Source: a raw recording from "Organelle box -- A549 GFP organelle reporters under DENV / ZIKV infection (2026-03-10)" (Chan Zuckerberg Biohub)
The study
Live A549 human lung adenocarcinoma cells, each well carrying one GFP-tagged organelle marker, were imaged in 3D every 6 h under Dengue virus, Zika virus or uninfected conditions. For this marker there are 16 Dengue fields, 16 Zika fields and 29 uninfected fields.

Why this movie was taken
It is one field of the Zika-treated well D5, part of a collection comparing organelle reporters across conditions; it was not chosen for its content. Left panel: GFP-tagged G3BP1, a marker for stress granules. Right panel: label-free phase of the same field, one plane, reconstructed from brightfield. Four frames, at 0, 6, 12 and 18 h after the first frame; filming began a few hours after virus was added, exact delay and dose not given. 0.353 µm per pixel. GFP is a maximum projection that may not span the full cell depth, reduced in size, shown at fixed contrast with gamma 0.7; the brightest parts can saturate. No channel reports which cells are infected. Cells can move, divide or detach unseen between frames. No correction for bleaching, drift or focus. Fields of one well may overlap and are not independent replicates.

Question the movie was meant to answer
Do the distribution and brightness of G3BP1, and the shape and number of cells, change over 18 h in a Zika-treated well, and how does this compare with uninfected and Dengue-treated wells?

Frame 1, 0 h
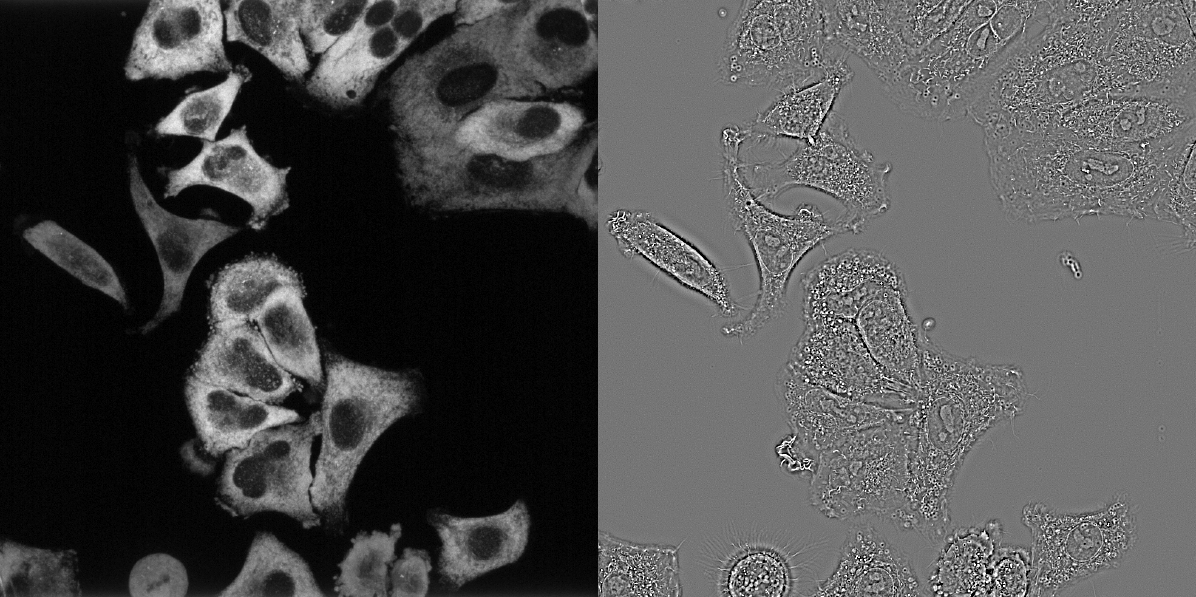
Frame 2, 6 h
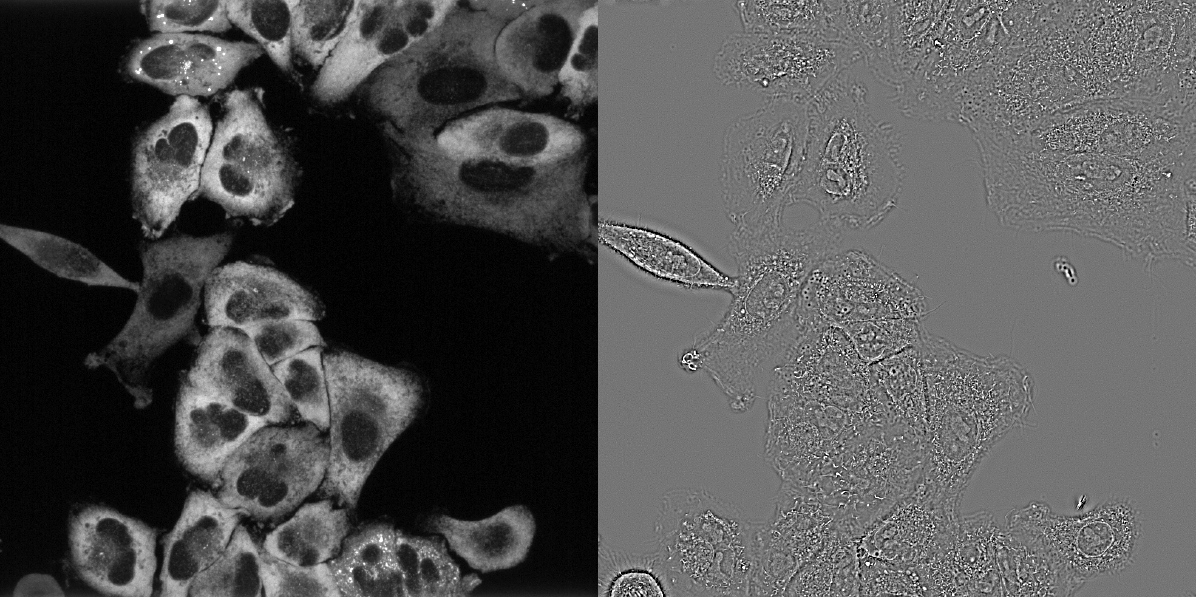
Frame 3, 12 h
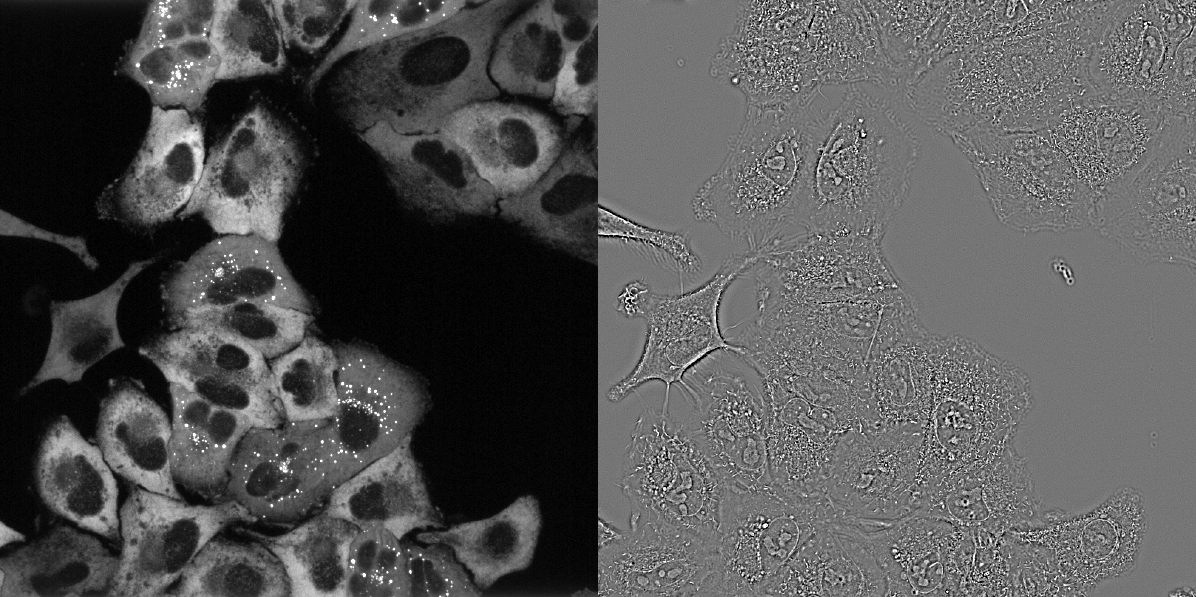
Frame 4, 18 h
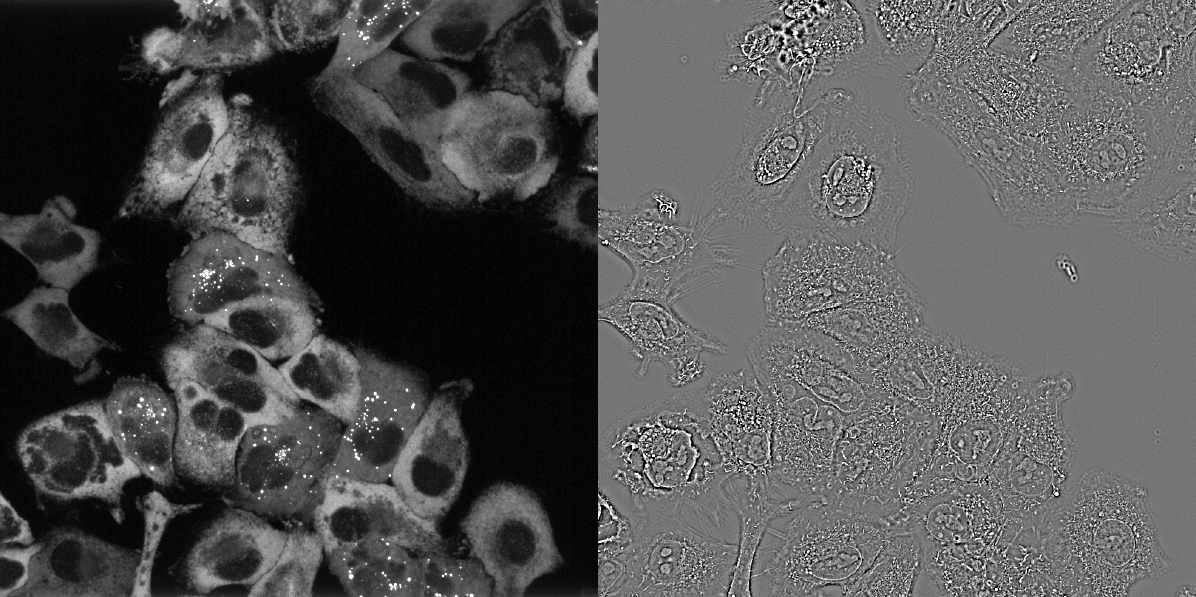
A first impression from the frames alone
Rounded perinuclear zone of intermediate G3BP1 seems to precede granules, which then gather in or beside it. At 6 h the two-lobed cell and the cell below it have a rounded area of reduced G3BP1 set into a nuclear concavity. At 12 h each has its densest group of foci at about that place. The left-hand neighbour shows a similar zone at 12 h without foci, and foci over the same part of the cell at 18 h. The top cell's foci are also concentrated on one side of the nucleus at 12 and 18 h. Flavivirus replication membranes collect beside the nucleus, so granules may nucleate at or be held around that site, where exported viral RNA would be concentrated. The centrosome/Golgi region is the main ordinary alternative. The notes treat the zone only as a possible infection sign with diverging fates; the zone-then-foci order and shared position are a further, testable claim. Other zone-bearing cells had no foci by 18 h.

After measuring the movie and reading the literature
Dim patch beside nucleus also in uninfected cells
In some Zika-treated cells bright G3BP1 dots gathered near a dim patch beside the nucleus, but similar, equally dim patches were found in uninfected cells, and how dim the patch was did not tell which cells would form dots.

The first reader saw a rounded, G3BP1-poor patch beside the nucleus that seemed to come before granules and mark where they gather. The pictures bear this out in the three cells named for that order: patch first, foci nearby six hours later. Examples also appear by eye in two other fields of the same Zika well.

The tests that would settle the cause cannot be run: no virus, ER, Golgi or centrosome marker and no z-stack. Patch frequency was not scored blind either. What could be tested goes mostly against the proposed meaning. Patches are seen in both uninfected fields, and 32 of 35 hand-chosen uninfected points had a depth of 0.30 or more (median 0.44), much as in Zika cells that gained foci (13 of 13, 0.48) or did not (14 of 16, 0.44). Cleaner points gave the same answer, including against uninfected cells at the same hour. Because the points were chosen as patches, this shows similar depth, not equal frequency. The patch was also faintly present at 0 h, so it did not first appear just before the granules.

Shared position is a tendency at most. Projecting the earlier patch forward, foci were enriched beyond the 95th percentile of random near-nuclear sites in 1 of 5 cells, at the 84th to 89th in two, and not clearly in the large right and top cells. Peak counting was weaker, and in three of the five the densest site was over 10 µm from the predicted one.

The simplest reading, inferred, is that foci sometimes collect in the normal juxtanuclear region. Near-nuclear coalescence occurs without virus (PMC3216988, abstract only). The nearest opened paper found Zika RNA depleted from G3BP1 granules, and G3BP1 not enriched at replication organelles, in RNase L-knockout A549 (PMC10830107); Huh7 data disagree (PMC6613768).

Some measurements count against a wholly normal patch. Dengue patches had weaker central puncta than uninfected ones at the same hour (11 v 9, p=0.012). Zika pre-foci patches were smoother than all uninfected points (p=0.016), but not than time-matched ones (p=0.16). Two Dengue cells, selected for it, filled the site with a bright G3BP1 mass at 18 h. Placement on puncta may have biased this comparison.

Projection could contribute: a nuclear lobe partly covered by cytoplasm would look grey, and saturation merges clustered foci. Staining for dsRNA or NS3, pericentrin and a Golgi marker, with z-stacks, would decide. The record reports no results and has no paper.

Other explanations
1. Viral replication compartment that organises granules (about 12%). For: flavivirus ER gathers beside the nucleus (PMC10754076); some patches look smooth and round before foci; 2 Dengue cells, picked because they had them, show a patch at 12 h and a bright G3BP1 mass there at 18 h; weaker Dengue puncta; G3BP1 with dsRNA in Huh7 (PMC6613768). Against: similar depth in uninfected points; no prediction; only 1 of 5 cells beyond the 95th percentile; Zika RNA depleted from granules and G3BP1 not enriched in replication organelles in RNase L-knockout A549 (PMC10830107). Decisive test (dsRNA/NS3 stain) cannot be run here.
2. Normal region smoothed or enlarged by viral ER, granules merely beside it (about 15%). For: Dengue punctum and pooled Zika texture results; dsRNA aggregates beside granules in PMC10830107 under hippuristanol. Against: no depth difference; no time-matched Zika texture difference.
3. Projection: a nuclear lobe partly covered by cytoplasm would look grey in a maximum projection (about 8%). For: patches adjoin lobed or concave nuclei. Against: puncta within many patches. Not testable without z.
4. Chance or foci simply favouring central cytoplasm, with no link to the patch (about 5% for all cells). For: 2 of 5 cells at the 46th and 60th percentiles. Against: 98th in one, and compact clusters elsewhere.
Also unresolved: stress granules or RNase L-dependent bodies, which PMC10830107 says wild-type A549 make after dsRNA.

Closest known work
Nearest opened: PMC10830107. A549, Zika, 24 h; about 10% of infected cells had G3BP1 granules; viral RNA depleted from them; G3BP1 not enriched in replication organelles. Differs: fixed, RNase L-knockout, no time order. What is left as new is only the live order, dim patch then foci near it, in a handful of cells.
PMC6613768 (opened): Huh7, G3BP1 colocalises with dsRNA, NS5 and E; fixed, no dim patch.
PMC10754076 (opened): live ER gathering into a perinuclear main compartment; compares it with 'perinuclear similar regions' of about equal area share (about 22%) in uninfected cells; no G3BP1 in the passages read.
PMC5531678 (opened): Zika recruits TIAR to perinuclear RNA/NS1 sites; cites JEV capsid-Caprin-1 holding G3BP1 near the nucleus.
PMC5225315 (opened): Dengue and Zika suppress stress granules.
PMC13497286 (opened): live G3BP1-GFP with MHV and SFV; MHV RNA absent from granules.
PMC3216988 (abstract only): drug-induced granules start diffuse and coalesce near the nucleus, no virus needed.
No paper found reports a G3BP1-poor patch preceding granules; searches were limited.

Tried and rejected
Automatic nucleus/patch segmentation: picks often fell on cell borders. Automatic test of whether uninfected puncta sit in dimmer cytoplasm: threshold caught texture (807 and 389 peaks), and the result went the wrong way for my reading (surround 0.82 v random 0.76 and 0.82 v 0.81), so it gives no support for the centrosome idea. Spot counts per frame: too permissive. First texture script failed; corrected in a check. Punctum loss as a Zika-specific sign: present in pooled data, absent at matched time; in Dengue present at matched time (p=0.012). Not done: blind patch frequency, position test outside the main movie, phase-panel analysis.

